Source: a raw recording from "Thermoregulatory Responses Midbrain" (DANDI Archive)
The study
Larval zebrafish, presumably head-fixed, are warmed by a laser whose power follows a random wave (0.005-0.075 Hz) while two-photon microscopy records neuronal calcium plane by plane and the tail is tracked. It concerns thermoregulatory responses in the midbrain.

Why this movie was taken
It is one recording of many, plane 7 of 30 in fish 6 (7 days old, mitfa-/-; elavl3-H2B:GCaMP6s; vglut2a-mCherry), collected to sample activity through the region; it was not chosen for what it shows. The field is labelled ventral midbrain and can include adjoining cerebellum and hindbrain. Left: nuclear GCaMP6s fluorescence, each dot a neuron's nucleus, brighter as calcium rises. Right: rise above each pixel's 30th percentile, scaled by photon noise; speckle is noise, and movement or focus drift can show. mCherry is not shown. Clip 0-490.3 s, 168 frames, each averaging 7 raw frames (about 2.9 s), so brief events are blurred. Pixels 1.04 µm. Smoothed, rigid drift correction up to 2 µm, no bleaching correction; the picture may be rotated or mirrored. Temperature starts at 22.5 °C, passes 28 °C by 30 s, then fluctuates at about 26.6-29.8 °C. The first seconds may reflect scan onset.

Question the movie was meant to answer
Does neuronal activity in this plane change with temperature or tail movement, and if so where and when?

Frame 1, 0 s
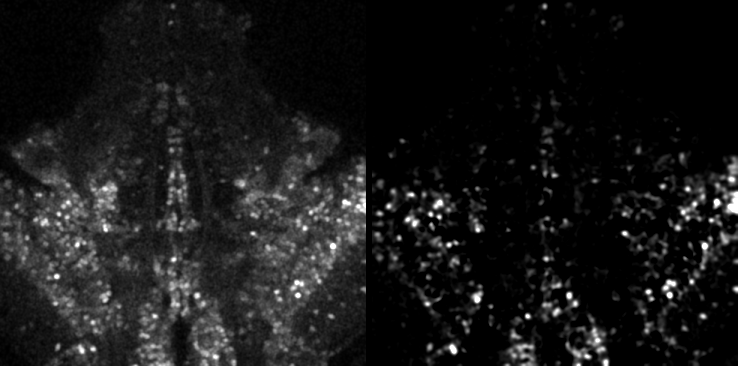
This is a slice through the living brain of a week-old zebrafish, where neurons sit in dense bilateral populations and a thin midline column, separated by dim, nucleus-poor regions that are probably neuropil and fibre tracts. Each neuron carries GCaMP6s in its nucleus: firing opens calcium channels, calcium spreads into the nucleus, and fluorescence rises and decays over seconds, so the signal reports sustained activity better than single spikes. In larval zebrafish generally, trigeminal and other sensory neurons detect heat, hindbrain circuits turn temperature and its rate of change into swim commands, and reticulospinal neurons drive the tail. The laser's fluctuating heat will test whether neurons here follow temperature, its change, or swimming.

At the outset, at about 22.5 °C and before most of the warming, many neurons already stand above their own later low level. They are scattered through both lateral populations and the paired groups beside the midline at the end opposite the narrow, dim part of the brain, with the strongest patch at one lateral edge. Neighbouring nuclei differ, suggesting a mixture of active and quiet cells. This could be ongoing activity, a response to the cool start, or to the scanning light switching on; bleaching or a focus shift could add to it, so one frame cannot assign a cause.

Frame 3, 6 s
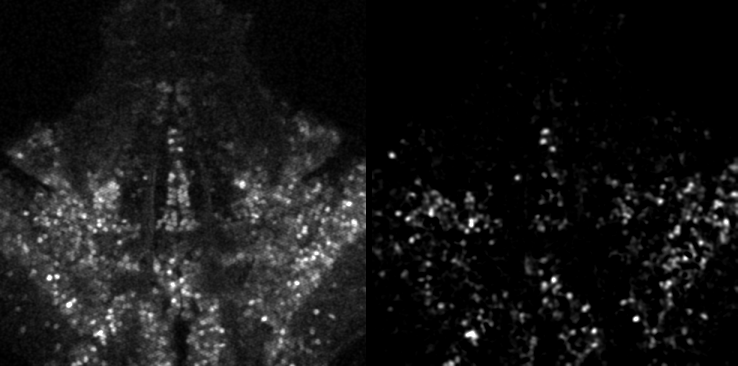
The brain probably shifts in depth during these seconds, so most of what changes cannot yet be read as neurons switching on or off. Between 0 and 6 s the raw fluorescence itself rearranges: the midline nuclei separate more crisply, the outermost parts of both lateral populations dim, and different bright nuclei appear where others had been. Calcium in a nucleus can rise within seconds, but it would not redraw the boundaries of cell groups and tracts. The tail record shows no movement here, while temperature climbs from 22.5 to about 24 °C, so tissue expanding as it warms, or settling after the scan starts, is likelier than a swim.

Some real decay may lie beneath this. The strong patch at one lateral edge persists at 3 s and is much weaker by 6 s, compatible with GCaMP6s decaying after an initial burst, but also with those cells leaving focus. A few midline nuclei toward the narrow end brighten steeply by 3 s and remain high at 6 s, as neurons driven by the warming would, which makes them better candidates for sustained activity. The earlier mention of a focus shift gains weight.

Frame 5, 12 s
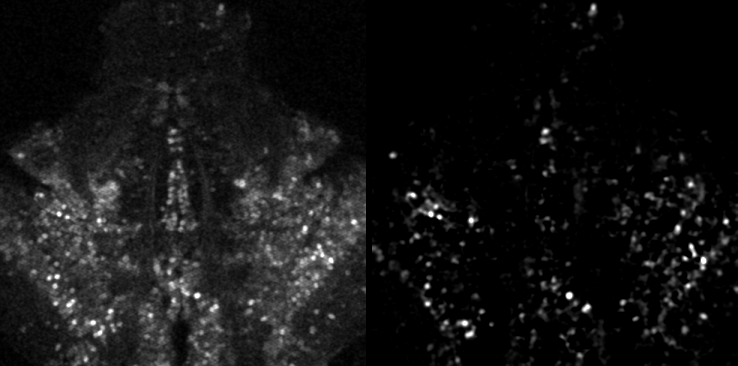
As the fish warms from about 24 to 25 °C without moving its tail, a sparse set of neurons stays active or gains signal while the broad early elevation fades, especially in the lateral population that began strongest. The midline nuclei toward the narrow end hold nearly steady from 3 to 12 s, which suits a response to warming better than a decaying onset burst. Elsewhere, one nucleus beside the midline, toward the wide end, brightens by 9 s and stays high at 12 s; a second close by strengthens more gradually, while a neighbour dims. A small lateral cluster also climbs, and several nuclei stand out in the opposite lateral population. A few cells may thus follow heat or its rate of change while others settle, with GCaMP6s blurring the onsets; with the tail still, swimming is an unlikely cause.

The slice may still be moving slightly: the midline group near the narrow part changes shape, and a fine arching border appears there, so some risers may be entering focus. A single ramp cannot separate temperature sensitivity from onset effects.

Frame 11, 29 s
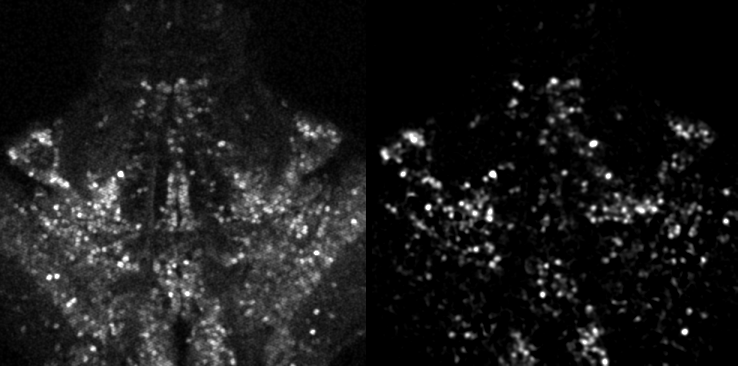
The fish probably makes its first swim as it nears 28 °C, and both the brain's position and its activity change with it. The tail, still until then, moves for about a tenth of the 20-30 s interval. From 12 to 23 s the same nuclei stay in view, making the slice steadier than the last note implied. Over this stretch many lateral neurons lose signal gradually, consistent with calcium settling after early activity, though bleaching could contribute; the midline nuclei toward the narrow end stay bright while the temperature climbs. The bright nucleus beside the midline at the wide end holds until 23 s, weakens at 26 s and is gone at 29 s.

By then both lateral tips, the inner parts of both lateral populations and a row at the narrow part's base have brightened together, the largest shared rise so far. Swim-related input could recruit such paired groups within one frame. But the midline column also changes shape and the fine arching border fades, as when different cells enter focus, and a swim could cause both movement and firing.

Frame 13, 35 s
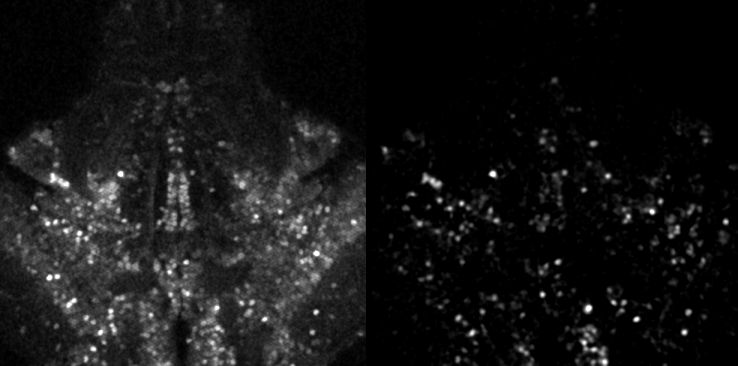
The burst of bilateral signal at 29 s subsides within about 6 s, mostly as calcium falling after a brief shared input. By 32 s the lateral tips, the inner lateral populations and the row at the narrow part's base have all dimmed, the tips to roughly half, while the same nuclei remain recognisable. The tail is still again from 30 s and temperature has nearly levelled off near 28 °C, so neurons recruited around the swim would now be falling silent. Graded, matched fading on both sides fits GCaMP6s decay, so a real response gains weight.

The brain does not return to its earlier depth. The picture from 29 to 35 s changes only gradually and remains unlike the one before the swim, as if the tissue settled in a new position. A nucleus at the inner edge of one lateral population stays bright to 35 s, and a small cluster below that side's lateral tip also outlasts its neighbours, making continued firing plausible there. New bright nuclei near the wide end appeared with the shift and may simply have entered the slice.

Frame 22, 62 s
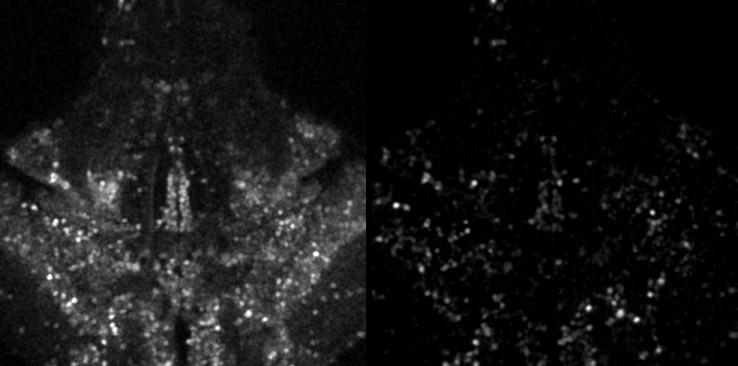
A few neurons now fire in repeated bouts while the population around them settles. The nucleus at the inner edge of one lateral population falls by 41 s, recovers at 44 s, is strong from 47 to 56 s and is low again by 62 s, so the earlier suggestion of continued firing there should become intermittent firing. A small group between it and the midline brightens at 47-53 s and fades with it, while nearby tracts and nuclei hold their shape; shared input is therefore more likely than refocusing. A nucleus in the opposite lateral population, bright at 35 s, quiets and flares again around 56-59 s, so activity is not simply brain-wide. Temperature stays within about 28.2-28.8 °C, whereas the tail resumes brief movements after 40 s, so swims are a more likely drive for the inner-edge bouts than heat, though not a proven one.

The midline nuclei toward the narrow end, bright throughout the initial warming, dim as the temperature levels off, as expected of cells driven by warming. Slow depth drift may continue: nuclei appear in the narrow part from 41 s and persist, the midline column fills in, and the arching border fades.

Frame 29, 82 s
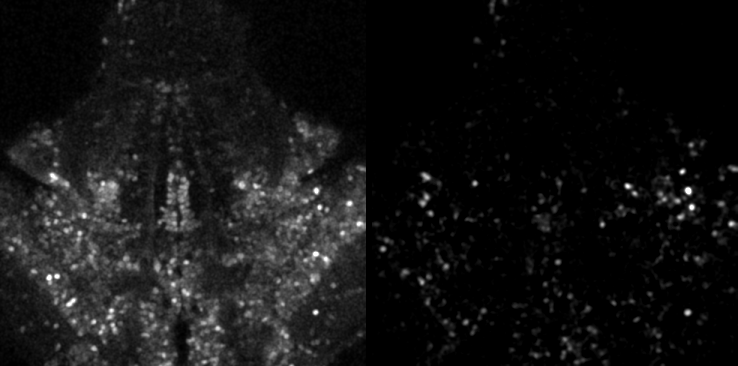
Activity passes between neuron groups as the temperature, level until 70 s, begins to fall. From 62 to 70 s, a cluster near the midline at the wide end stays high with little change, as expected from sustained firing or slow nuclear calcium decay. By 76 s most of it is weak. The fine arching border at the narrow part's base has returned and neighbouring nuclei have changed, in a stretch when the tail moved, so part of that loss is probably cells leaving focus.

The rise that follows is more convincing as activity. Between 70 and 80 s the fish cools from about 28.5 to 27.5 °C. A compact group partway toward the wide end of one lateral population, and a weaker one at the mirror position, brighten at 76-79 s. In the lateral population below the other tip, one nucleus is bright at 76 s and then weakens, while its neighbours climb through 79 and 82 s; the small cluster below the opposite tip is also active. Cooling is a plausible shared drive for these paired groups, but a swim in the same interval could contribute.

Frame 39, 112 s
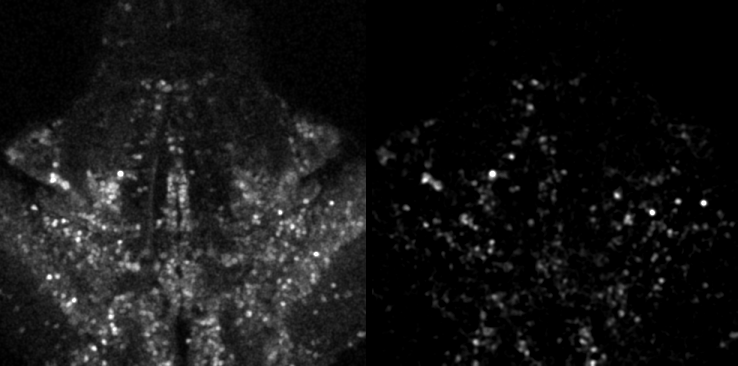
Two compact groups of neurons, just below the two lateral tips at mirror positions, fire one after the other as the fish cools to its local minimum near 27.2 °C. The group on one side peaks at 85 s and is fading as its counterpart peaks at 88-91 s; both are weak by 97 s. This course fits summed spikes followed by GCaMP6s decay, and it happens while the midline column and tracts keep their shape. The opposite side's fading is therefore the tail of its own slightly earlier burst, so a shared drive with unequal timing remains likely. The tail is still from 80 to 90 s, which speaks against a swim.

From 95 s the fish warms again, to 29 °C at 110 s, and other cells take over. A pair of nuclei at near-mirror positions in the inner lateral populations rises, on one side from 97 s and on the other by 106 s, both peaking at 109 s, probably because of the warming. A nucleus at one inner edge also switches on at 103 s and stays bright to 112 s while the picture is steady, so sustained firing is likelier than refocusing. The diffuse rise at 112 s comes as the tail moves.

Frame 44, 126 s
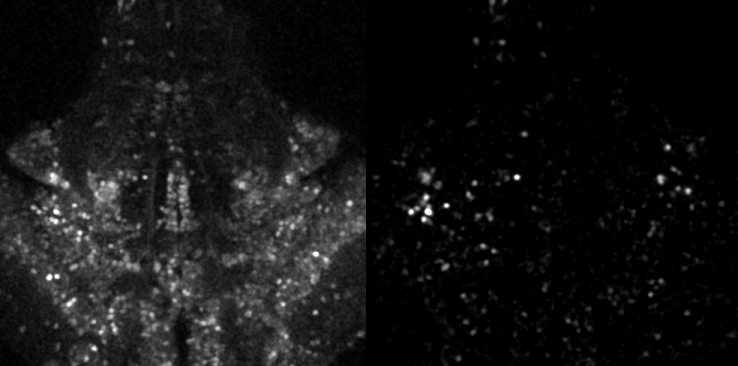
The fish swims and then begins to cool, and different neurons mark the two events. At 115 s signal rises in both lateral populations, the row at the narrow part's base and the inner edge, during an interval with much tail movement; the tissue keeps its shape, so this shared rise is mostly firing, probably swim-related.

Temperature then drops from 29 °C at 110 s to 28.2 °C at 120 s. Toward the wide end of one lateral population, a tight cluster turns on by 117 s, stays strong at 120 s and is much weaker by 126 s, with a dimmer group at the mirror position following the same course. As they wane, neurons nearer that side's lateral tip rise, several together from 123 to 126 s, and the mirror group below the opposite tip starts to climb at 126 s. Cooling may drive all of these, through inputs with different delays.

The inner-edge nucleus is bright at 115 s and roughly halves in each of the next two frames, as nuclear calcium does after firing stops. Nuclei in the narrow part reappear as the row at its base fades, so slow depth drift may contribute.

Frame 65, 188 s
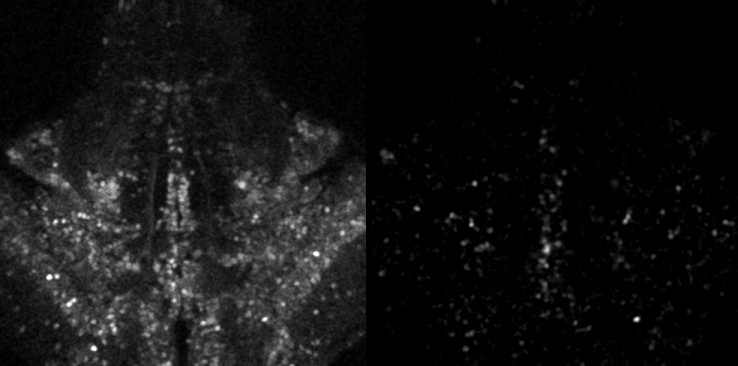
A small neuron group partway toward the wide end of one lateral population fires each time the fish cools, together with a dimmer group at the mirror position. It lights at 132-138 s and again at 147 s, while temperature slides from about 28.3 to 26.6 °C. It is quiet at 156-167 s as warming resumes, returns in nearly the same arrangement at 173-176 s during a brief dip, and is silent by 188 s as the fish warms. It is the same cluster that burst at 117-120 s. The tail barely moves between 120 and 150 s, so swims do not explain these bouts; falling temperature does.

The two groups below the lateral tips also fire as a pair. The one bright at 126 s declines from 132 s while its mirror partner peaks at 132-138 s, so they overlap for many seconds. The first shrinks to one dominant nucleus by 147 s and partly recovers at 161-167 s.

Midline neurons gain signal gradually from 147 s. As temperature climbs at 185-188 s, the near-mirror pair in the inner lateral populations lights up again, and the arching border returns, so some depth drift may accompany the change.

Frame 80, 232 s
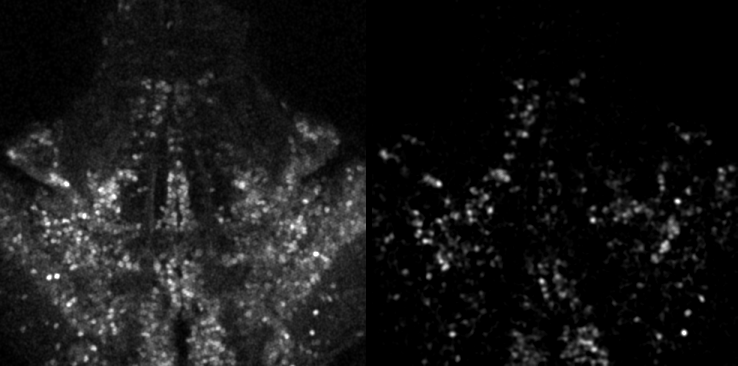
As the fish warms from about 27 to 29.3 °C, a pair of nuclei at near-mirror positions in the two inner lateral populations fires in step, peaking at 191-194 s and again at 206-208 s. Both fall silent by 217 s, when warming pauses in a small dip, and return at 223 s as it resumes, so they probably report rising temperature. The lateral group linked to cooling behaves in the opposite way: silent from 188 to 211 s, it fires at 214 s, in the dip, and is off again by 223 s. The tissue around it looks the same, so this is a brief bout of firing and not refocusing.

Weaker shared rises come at 200 and 208 s. At 223 s, in an interval with much tail movement, a string of nuclei beside the narrow part and a knot of cells in the lateral population on that side brighten. Then at 232 s both lateral populations, nuclei along the narrow part and the paired groups at the wide end stand out together, just after the swimming ends and as temperature starts to fall. The narrow part and wide-end groups are also redrawn, so some displacement probably adds to the firing. The inner-edge group is active at 200 s and from 223 s.

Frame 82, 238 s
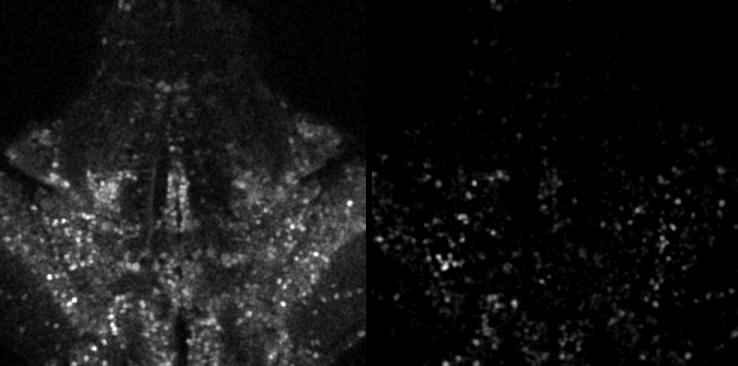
Two compact neuron groups, at mirror places in the two lateral populations, fire more strongly by 235 s just as the widespread signal around them collapses. They are the lateral group that fires on cooling and its counterpart, and temperature is again falling, from 29.7 °C at 225 s to 29.0 °C at 235 s. The tail is recorded as still, so cooling explains this better than a swim. The midline column and tracts still look much as they did at 232 s, and neighbours dim while these groups rise, so local firing explains the rise better than refocusing. The small inner-edge group fades only gradually, which supports real firing there.

Nuclei along the narrow part fade within one frame, quickly for a nuclear calcium reporter, so a brief depth excursion probably added to the 232 s pattern. By 238 s the arching border is back and the wide-end groups are redrawn, so the slice has shifted. Both mirror groups weaken together as the temperature turns up again, though refocusing may hasten the loss.

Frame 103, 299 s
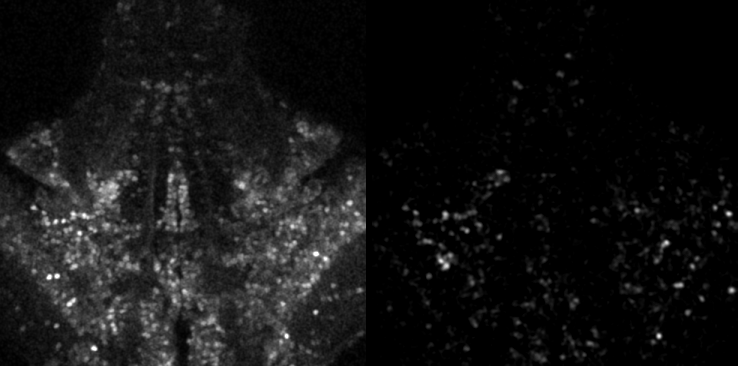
The mirror-image lateral ensemble fires through a long cooling and pauses whenever it is interrupted. It is silent at 247-250 s near 29.7 °C, strongest at 258 s as temperature starts down, weaker but active at 264-279 s, strong again at 282-288 s, nearly silent at 291-294 s when temperature ticks up from 27.8 to 28.0 °C, and back at 299 s as cooling resumes. The return at 282 s and the pause at 291 s come with a steady picture, so they reflect firing. A band of neurons between the ensemble and the tip keeps its own timing, active from 264 to 288 s.

A second, broader event overlaps the first bout. At 255 s both lateral populations, the lateral tips, the inner-edge group and the row at the narrow part's base brighten together in an interval with tail movement, as strongly as at 232 s. The slice is displaced between 247 and 255 s, so a swim probably moved the tissue and recruited neurons. The inner-edge group rises again at 276-288 s, and a string beside the midline flares at 288 s without a change of shape, so it probably fired. Another depth shift redraws the picture at 299 s.

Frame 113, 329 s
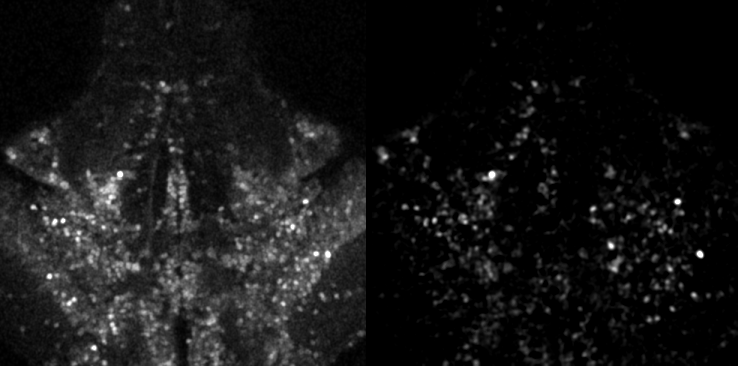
The mirror-image lateral ensemble stops, restarts and stops again as small temperature changes reverse. It is active at 299-302 s as temperature reaches about 27.3 °C, low at 308 s after a rise of a few tenths of a degree, active at 311-314 s as the temperature dips slightly, and silent from 320 s as it climbs to 28.7 °C. The gap at 308 s thus fits a real pause, although both tips, the midline and the row at the narrow part's base brighten then, with tail movement in the preceding seconds. At 320-326 s the near-mirror pair that responds to warming lights up instead. A band of neurons nearer one tip stays active to 320 s, on its own timing.

At 329 s, in another interval with tail movement, signal spreads through both lateral populations and the narrow part and midline are redrawn, resembling 29 and 232 s. A swim could cause both movement and firing. The inner-edge group, almost silent at 323 s, is among the brightest. A nucleus below the opposite tip was already bright at 314-320 s, so its activity does not depend on the displacement.

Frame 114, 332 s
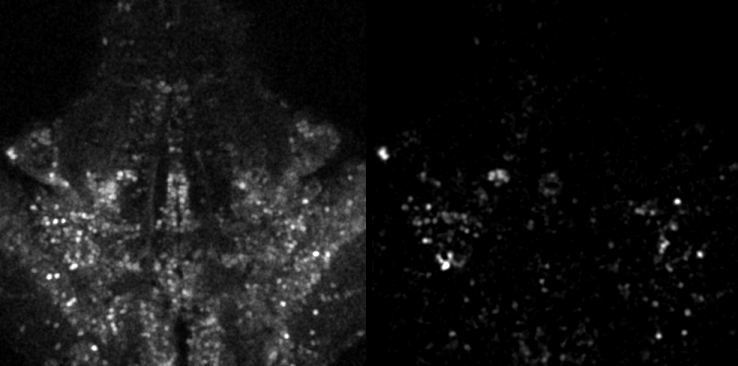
The broad pattern largely collapses within one frame while a more selective response to cooling takes over. In one lateral population, a tight V of adjoining nuclei partway toward the wide end becomes strongly bright, and the matching group in the opposite population rises with it. This is the ensemble seen since 117 s, and temperature has just turned down from 28.7 to about 28 °C, so it has begun another bout; the slice moves too, which may sharpen the step. The warming-responsive pair, bright at 326-329 s, is nearly silent, as expected if the two sets of cells report opposite changes.

Nuclei in the narrow part and along the midline lose signal together and the row at the narrow part's base dims, partly because the slice is moving and partly as swim-related activity ends. At the inner edge, the single brilliant nucleus gives way to several bright neighbours and the group as a whole stays as strong as at 329 s, so these neurons are still active. The tip on that side brightens as the opposite tip stays weak. Two nuclei in the opposite population stay bright across the shift, making them candidates for sustained firing.

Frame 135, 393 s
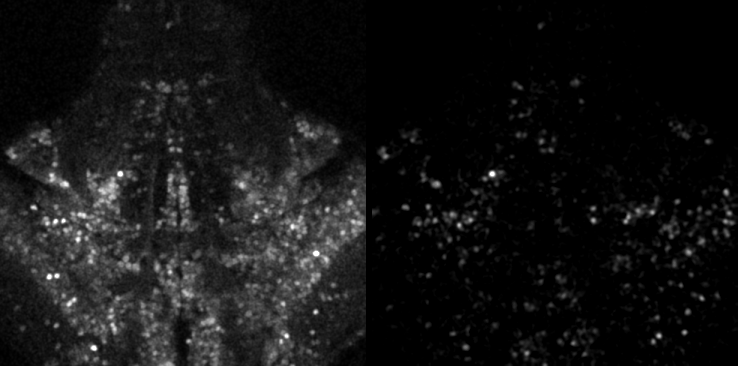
The mirror-image lateral ensemble fires two bouts about 20 s apart because the fish cools twice. Its tight V of nuclei, bright at 332 s, is gone by 344 s as temperature climbs back to 28.9 °C. In that pause the near-mirror pair that responds to warming is strongly active, at 341-344 s. Temperature then falls about 2 °C in 10 s, the steepest drop of the clip, and the V returns in the same arrangement at 349 s, reaches its strongest at 352 s with its mirror partner, and stays high to 361 s. It fades by 373 s with temperature flat near 27 °C, so it seems to follow the fall and not the cold itself. The tail is still from 330 to 350 s, so swims do not explain the onset.

Around 355 s many other neurons in both lateral populations and beside the wide-end slit also rise. Neurons nearer one tip keep other timing: several are bright at 341 s while the V is silent, and two stay strong at 364 s.

Milder bilateral signal peaks at 382 and 393 s, during or just after intervals with tail movement, with the inner-edge group and the row at the narrow part's base prominent; the picture stays steady, so this is probably swim-related firing.

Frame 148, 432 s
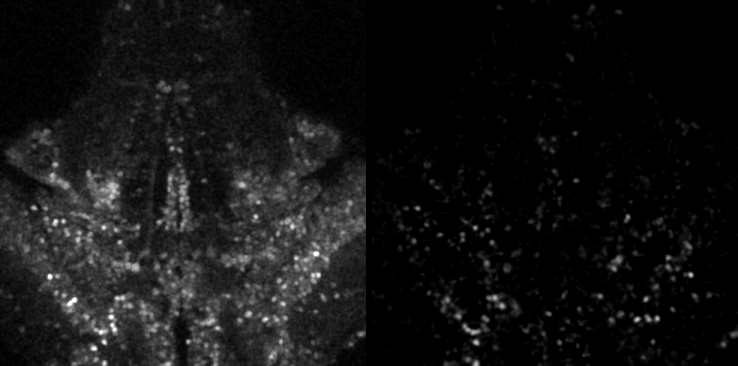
The mirror-image lateral ensemble stays silent through a long warming and fires as soon as it is interrupted. Its V of nuclei is absent from 399 to 414 s as temperature rises from about 28.8 to 29.5 °C, strong at 420-423 s and still bright at 426 s around a dip to 29.2 °C, and gone by 432 s as temperature reaches 29.8 °C. The midline column and tracts barely change when it turns on, so shared firing explains its return better than refocusing. That cells silent at 27 °C while the fish was warming fire at 29 °C during a dip shows that they follow the direction of change, not the temperature itself.

The matching group in the opposite population is active too, and at 423 s signal rises more widely, including the tips and the inner parts of both populations, in an interval with some tail movement. The inner-edge group is active at 402-423 s, strongest at 408 s, supporting real firing there.

At 432 s an arc of nuclei toward the wide end brightens on the ensemble's side. The raw pattern there and in the narrow part is redrawn, so another depth shift probably contributes to this and may add to the loss of the V.

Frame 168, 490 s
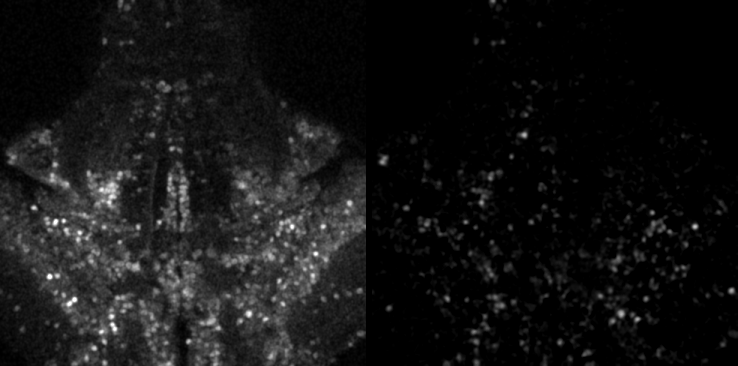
The mirror-image lateral ensemble fires through the last cooling and then falls nearly silent. Its V turns on at 437 s, climbs to 449 s, is weak by 461 s and essentially gone by 470 s, while temperature falls from 29.8 °C at 430 s to 28.0 °C at 455 s and then rises. The tail is still from 430 to 460 s, so this bout is not swim-related. The gap at 432 s coincides with a temperature peak and so separates two bouts, even if a focus change deepened it. The group at the mirror position is active too, peaking at 440 s, and many nuclei toward the wide end and along the opposite outer margin are raised from 437 to 452 s. The flare at both outer margins at 452 s is less certain, because nuclei in the narrow part appear then, as with displaced tissue.

After a quiet 461 s, temperature climbs and the tail moves again. The near-mirror pair that responds to warming returns at 470 s, and nuclei beside the midline and at the inner edge rise at 473-481 s, plausibly with swimming. The plane thus ends with the same two kinds of cell answering opposite directions of temperature change.

